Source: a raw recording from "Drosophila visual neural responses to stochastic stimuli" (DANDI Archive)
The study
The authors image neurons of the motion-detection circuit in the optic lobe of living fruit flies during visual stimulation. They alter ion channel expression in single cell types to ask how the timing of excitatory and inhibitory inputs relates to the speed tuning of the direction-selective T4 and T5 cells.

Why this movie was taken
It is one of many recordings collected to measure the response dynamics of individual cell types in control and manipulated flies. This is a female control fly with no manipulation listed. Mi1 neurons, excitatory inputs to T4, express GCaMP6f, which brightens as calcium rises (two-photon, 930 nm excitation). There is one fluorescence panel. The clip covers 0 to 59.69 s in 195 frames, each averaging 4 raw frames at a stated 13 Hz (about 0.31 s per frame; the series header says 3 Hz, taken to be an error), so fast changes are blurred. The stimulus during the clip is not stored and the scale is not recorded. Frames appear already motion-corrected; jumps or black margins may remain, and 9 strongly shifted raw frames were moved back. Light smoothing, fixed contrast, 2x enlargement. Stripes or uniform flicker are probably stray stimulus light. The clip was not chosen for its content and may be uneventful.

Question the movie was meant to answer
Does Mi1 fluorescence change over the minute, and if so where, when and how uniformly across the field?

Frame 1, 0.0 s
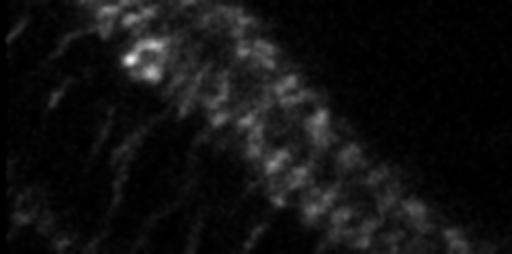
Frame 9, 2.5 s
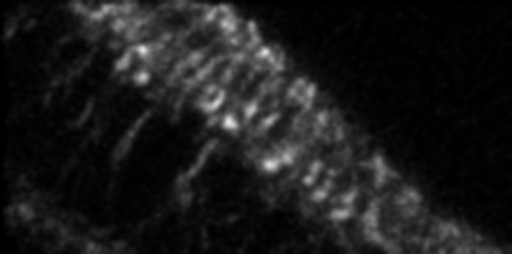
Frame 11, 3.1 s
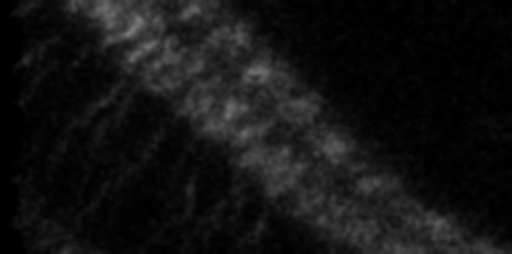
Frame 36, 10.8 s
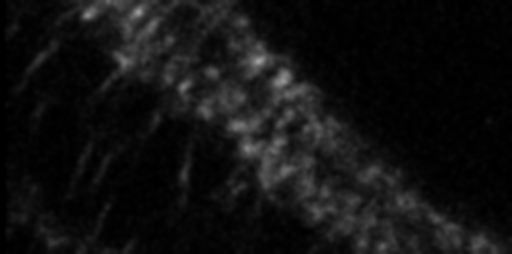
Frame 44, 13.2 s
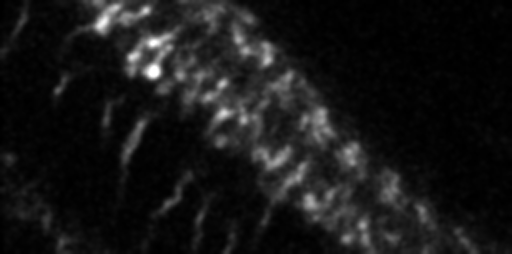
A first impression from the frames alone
Mi1 calcium shifts between sustained high and low levels about every 10 s across the whole array. Seen: frames with similar arbor layouts differ by a quarter to a half in the falls and about twofold in some rises (18.5-19.4 to 20.6 s; 39.1 to 41.5 s; 42.5 to 47.7 s), while unlabelled tissue stays dark. High phases last several seconds. Established: Mi1 cells view separate points in space and respond to local brightening. Inference: a five-second rise in mean calcium in all columns suggests a full-field drive. If the drive is fluctuating light with an unchanged mean, Mi1 calcium must be rectified, because a linear reporter would average to no change. A state-dependent global modulation of the medulla is a less likely alternative.

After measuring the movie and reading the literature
Mi1 cells brighten on a ten-second clock
Calcium in a field of fly visual neurons goes up for about five seconds and down for about five seconds, with the same ten-second period in 5 of 6 flies examined, which is what a timed visual stimulus would produce, though the stimulus itself was not stored.

The tests that would settle the cause, alignment to a stimulus log and recording in darkness, cannot be run here. What follows is therefore firm on the rhythm and inferential on its origin.

Mi1 neurons relay local brightening to the fly's T4 motion detectors. In this control fly their calcium alternates between higher and lower levels all minute: 64% of the variance lies at 10.0 s, beyond red-noise surrogates, with highs above lows in 6 of 6 cycles, by 1.35 to 2.21-fold. All 16 sub-regions, in both arbor tiers, peak within 0.4 s, but amplitude is larger mid-band than at the ends: in phase, not uniform.

The brain moves, and that counts against a naive reading. Image pattern explains 42% of log intensity against 65% for the cycle, and two of the reader's example rises are only partly matched in depth. Matched frames still differ about 1.5-fold, with every one of 69 matched low frames dimmer than its partners. The empty region stays nearly flat. Smoothing, 0.31 s averaging and motion correction cannot create a 10 s rhythm, but they blur onset peaks and fast flicker; the clip holds only six cycles.

The same period dominates in 4 of 5 other movies, so 5 of 6 flies. One shaky recording fails. One control cycles only in half the field, which I found after looking; the knockdown has mixed phases and only a 1.09-fold matched difference. A period shared across animals argues against an internal rhythm and for a timed stimulus.

Which stimulus is undecided. Fast fluctuations are larger in high phases in three movies and smaller in two; in the main movie stillness removes much of the excess. Cycles begin higher than they end in 15 of 35. So neither flickering light nor plain steps is established. Steps of 5 s ON and 5 s OFF are routine, and Mi1 answers them with a transient, a plateau and a return to baseline (PMC13211874). The reader's rectification argument needs equal mean light in both phases, which nothing here shows.

The source paper could not be opened. That Mi1 calcium rises during visual stimulation is its premise and is known, so I score this already known and of low interest. The remaining open reading, a sustained rectified contrast signal despite the contrast adaptation attributed to Mi1 (cited in PMC8967382), is untested and needs the stimulus file.

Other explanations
(1) Plain 5 s ON / 5 s OFF full-field steps: this exact 10 s epoch gives a peak, a plateau and a return to baseline in Mi1 (PMC13211874). For: 10 s period, sustained high; early exceeds late in all 5 cycles of the 15982393 right region (3 of 6 in the tile version). Against: no clear onset peak in main, 15982402, 15982957. About 0.25.
(2) Fluctuating stimulus whose mean light differs from the interleave: not excluded; removes the rectification argument.
(3) Internal or state-driven modulation: against, same period in 5 of 6 flies. About 0.03; darkness test missing.
(4) Depth/motion: explains a real share (42%) and distorts peaks; as sole cause about 0.03 in main. In 15982744 matching leaves only 1.09x in the whole-mask mean.
(5) Stray display light: main floor nearly flat, so under 0.02 there; possible contribution in 15982393, where dim surround also rises.

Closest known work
Nearest: PMC13211874 (opened). Same: Mi1, GCaMP6f, two-photon, 10 s epoch, sustained rise then baseline. Differs: known ON/OFF luminance steps with an onset transient; here stimulus unknown and transient not clear. Left as new: nothing shown, only the untested possibility of a sustained response to contrast at equal mean light.
PMC8967382 (opened): states, citing Matulis et al. 2020, that Mi1 shows almost instantaneous strong contrast adaptation; Matulis not readable (id tried from memory).
PMC11450186 (opened): 5 s ON/OFF flashes as a routine stimulus; no Mi1 responses in passages read.
PMC8891015 (opened): Mi1 voltage correlates positively with luminance in white noise; no slow alternation in passages read.
PMC8371135: not opened (title and opening).

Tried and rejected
- Depth as sole cause: rejected in main.
- Duplicates, saturation, floor changes: do not explain the cycle.
- 'Larger fluctuations in high phases' as proof of stochastic light: 3 for, 2 against, 1 unreadable; dropped as decisive. Log units inflate photon noise in dim phases, so either sign is weak.
- 'No onset peak' as proof: 15 of 35 cycles start higher than they end; dropped as decisive.
- Frozen-sequence test across cycles: 0.10 main, 0.05 15982957, 0.47 15982402 (shared ramp confounds); not interpretable (where hi/lo labels are swapped in movies with ratio below 1 because the fit ignored sign).
- Phase against absolute frame number differs between flies; stimulus start unknown.
- Dark floor as a luminance meter: uninformative.
- A check returned no output; rerun as a check.

